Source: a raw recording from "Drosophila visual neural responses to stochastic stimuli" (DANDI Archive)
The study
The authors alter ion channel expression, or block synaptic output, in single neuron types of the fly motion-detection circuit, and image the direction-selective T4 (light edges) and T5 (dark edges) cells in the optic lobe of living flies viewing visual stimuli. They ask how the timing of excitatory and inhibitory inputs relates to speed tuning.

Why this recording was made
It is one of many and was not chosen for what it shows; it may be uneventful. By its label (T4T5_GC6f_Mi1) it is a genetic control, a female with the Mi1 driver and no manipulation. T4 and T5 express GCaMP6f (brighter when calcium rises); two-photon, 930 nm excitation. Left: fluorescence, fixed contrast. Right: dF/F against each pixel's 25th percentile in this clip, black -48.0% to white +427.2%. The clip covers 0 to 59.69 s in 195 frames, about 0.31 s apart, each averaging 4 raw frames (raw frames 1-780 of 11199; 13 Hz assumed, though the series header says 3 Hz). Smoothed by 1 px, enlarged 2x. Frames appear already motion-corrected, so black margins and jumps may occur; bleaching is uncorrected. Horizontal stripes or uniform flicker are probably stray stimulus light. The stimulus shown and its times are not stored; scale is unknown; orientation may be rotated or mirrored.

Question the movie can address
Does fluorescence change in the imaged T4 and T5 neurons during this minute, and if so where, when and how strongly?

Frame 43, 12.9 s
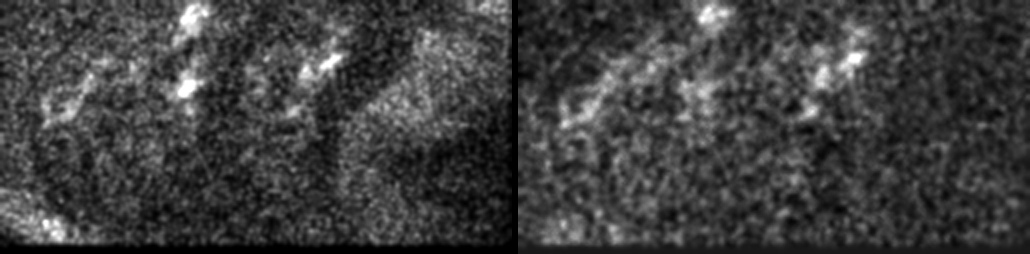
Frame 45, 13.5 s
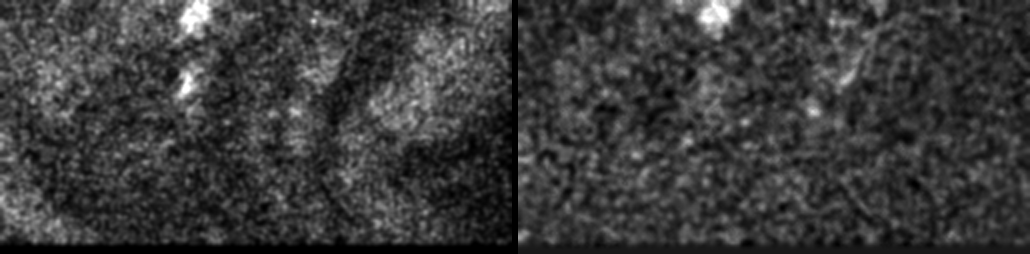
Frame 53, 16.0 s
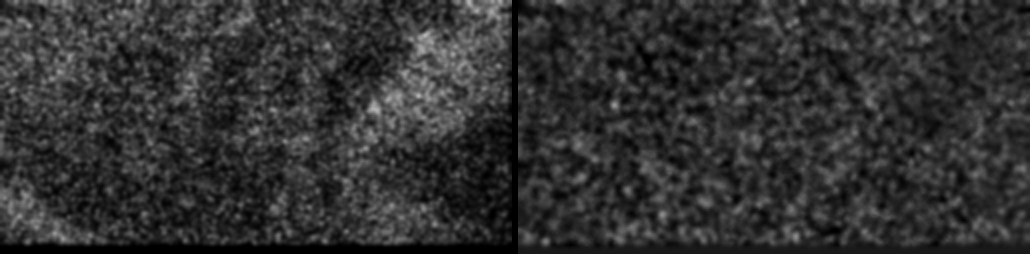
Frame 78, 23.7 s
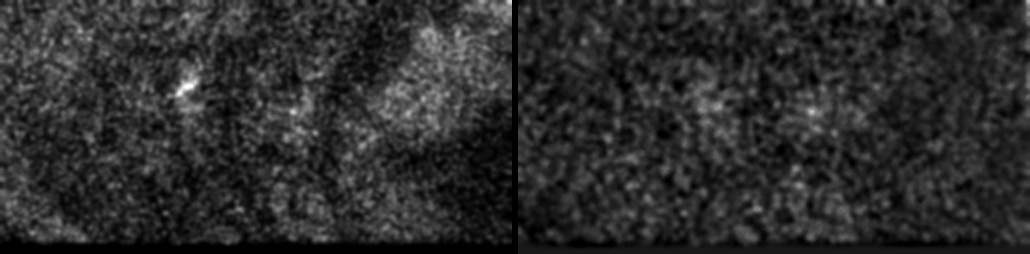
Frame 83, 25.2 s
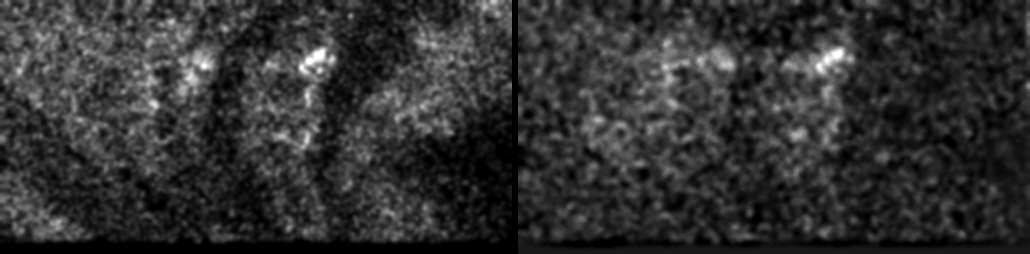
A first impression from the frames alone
Opposite sweeps may favour two adjacent sublayers of one strand. Seen: during the outward bursts the strongest sites lie beside the gap next to the dense band (12.9 s and 25.2 to 25.8 s). During the reverse bursts the strongest sites lie farther from that gap (compact focus at 36.9 to 37.2 s, beads at 45.2 to 45.8 s). This holds for both brightening and dimming, so contrast sign does not explain it. Established: neighbouring lobula plate layers 3 and 4 hold oppositely tuned terminals, and layer 4 adjoins the cell body cortex. Inference: this strand may contain layers 4 and 3, which would provide the direction readout the notes said was missing. There are exceptions: a spot near the strand's middle is active at both 12.3 and 33.2 s, and activity at 12.3 s nearer the lower margin is not clearly on the gap side.

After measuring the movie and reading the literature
Opposite motion lights different lobula plate depths, imperfectly
In one fly's motion-vision area, edges crossing one way lit mostly one side of a band (9 of 10 bright spots in its upper part) and edges crossing the other way more often lit the other side (7 of 10), but there are clear exceptions, the only other fly that could be tested did not show it, and layers with opposite direction preferences are already well known.

T4 and T5 terminals fill the lobula plate in layers, one per direction of motion. The first reader proposed that the strand nearest the dense band contains two such layers, because opposite sweeps seemed to light opposite sides of it.

The decisive tests are missing or went against the claim. Repeated trials, stimulus direction and a layer marker are not available in this clip. In the one other movie that resolves a responding two-part near strand, rec_15982404, all four sweeps peak on the same half. That half is also the noisier one in quiet frames and the other half hardly responds, so this is a failure to repeat rather than a refutation.

Seen in the main movie: the strand has two ridges, 7-9 and 33 px from the gap, with a trough between. In rows 15-85, 9 of 10 outward foci lie on the gap side and 7 of 10 reverse foci on the far side; quiet windows give none. Three of four sweeps have depth indices whose intervals exclude zero in the predicted direction: +0.69, +0.57 and -0.60. The fourth, the ON reverse sweep, is undecided (-0.03; foci 2 and 2). At the lower margin all three outward foci are on the wrong side, which leaves 9 of 13 overall, although depth there depends on how the strand is straightened. The focus at 36-38 s does not travel and should not count as a reverse response. ON and OFF direction maps do not agree over the whole field (-0.02).

Could processing have made this? Residual shifts are at most 0.4 px, and averaging four frames blurs time, not depth. Index size is sensitive to the traced edge: across 12 settings the OFF reverse sweep stays far-side in all, and the outward sweeps stay gap-side in 12 and 10. The excerpt holds only one sweep of each kind, so chance sampling of few terminals remains a strong rival.

In other flies, opposite ON sweeps reverse across a boundary in 3 of 3 movies measured, but OFF sweeps confirm the ON-chosen boundary in only 1 of 3. These flies include two genetic manipulations.

Inferred: direction-specific layers are the best explanation. Naming these halves 4 and 3 is plausible and untested. If the strand pairs are named correctly, rec_15982404 hints that the sweeps are mainly horizontal, but the main movie's far strand does not support this.

The source paper could not be opened. Layer-wise direction preference is stated in PMC5582866 and mapped in PMC5047565 and PMC8769539. What is seen here is an imperfect, single-trial glimpse of known organisation; nothing new is claimed.

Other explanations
1. Sparse sampling of a few responsive terminals in one plane, one trial: about 0.4 as the main cause of the near-strand pattern. For: 20 foci in all, signs flip between row blocks, not repeated. Against: three burst indices exclude zero in rows 15-85 and quiet windows give 0 foci. With four bursts, a test on burst labels could not reach p below about 0.17, so burst-level significance cannot be claimed.
2. The near strand is one layer with patchy terminals: about 0.1. Against: a clear trough in the mean profile over two row ranges.
3. Curved or tilted strand giving wrong depth: about 0.15. For: index size, and two A-off settings, change with a 4 px edge shift; the lower margin depends on the straightening method. Against: it cannot by itself reverse opposite sweeps through the same rows.
4. Motion, stray light, frame averaging or display: below 0.03. Shifts at most 0.4 px; background steps are roughly uniform and were subtracted.

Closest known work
Nearest: PMC8769539 (opened, passages): two-photon T4/T5 direction tuning mapped onto lobula plate layers A-D, positions referenced to the cell bodies; layers C and D tuned up and down, A and B broader and diagonal; dorsal planes show hardly any C/D responses, so planes can differ. Same kind of map, 14 flies, known stimuli. Different here: one trial, unknown direction, no layer names.
PMC5582866 (opened, passages): states layer 1 (most frontal) front-to-back, 2 back-to-front, 3 upward, 4 (most posterior) downward. The same principle.
PMC5047565 (opened): GCaMP maps of T4/T5 terminals for cardinal and diagonal gratings in four adjacent layers.
PMC5997761 (opened, passages): the same layer order; Connectin marks layers 3/4 and could settle the naming.
PMC12724164 (opened, passages): T4/T5 dendrite anatomy; not a depth-of-response study.
PMC3830704 (cited for the original layer map): not available, not read.
Nothing is left as new beyond unexplained exceptions in a single trial.

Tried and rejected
Straightening along strand normals smeared rows far from the edge; replaced by horizontal depth. Valley-based straightening put outward peaks at about 37-38 px, OFF reverse at 20 and ON reverse at both; it moves the lower-margin foci toward the gap side, but its trace appears to cut across strands there, so it is reported and not relied on. ON/OFF whole-field direction-map correlation was -0.02 in this movie (no agreement, against a clean layer map) and 0.17-0.48 in four others; a comparison map was positive in all five (0.09-0.28), so it is not proof.

My first submission said the far-strand split held in '3 of 3' movies. That was too strong: those boundaries were picked after seeing the maps. With the boundary fixed from ON and tested on OFF, rec_15982404 keeps its reversal (+0.37, -0.56), rec_15983117 does not (+0.34, +0.22) and rec_15982733 has almost no OFF outward response (-0.05, -0.99). Bootstrap intervals for rec_15982404's outward sweeps include zero. One printout failed; kymographs were used for travel.

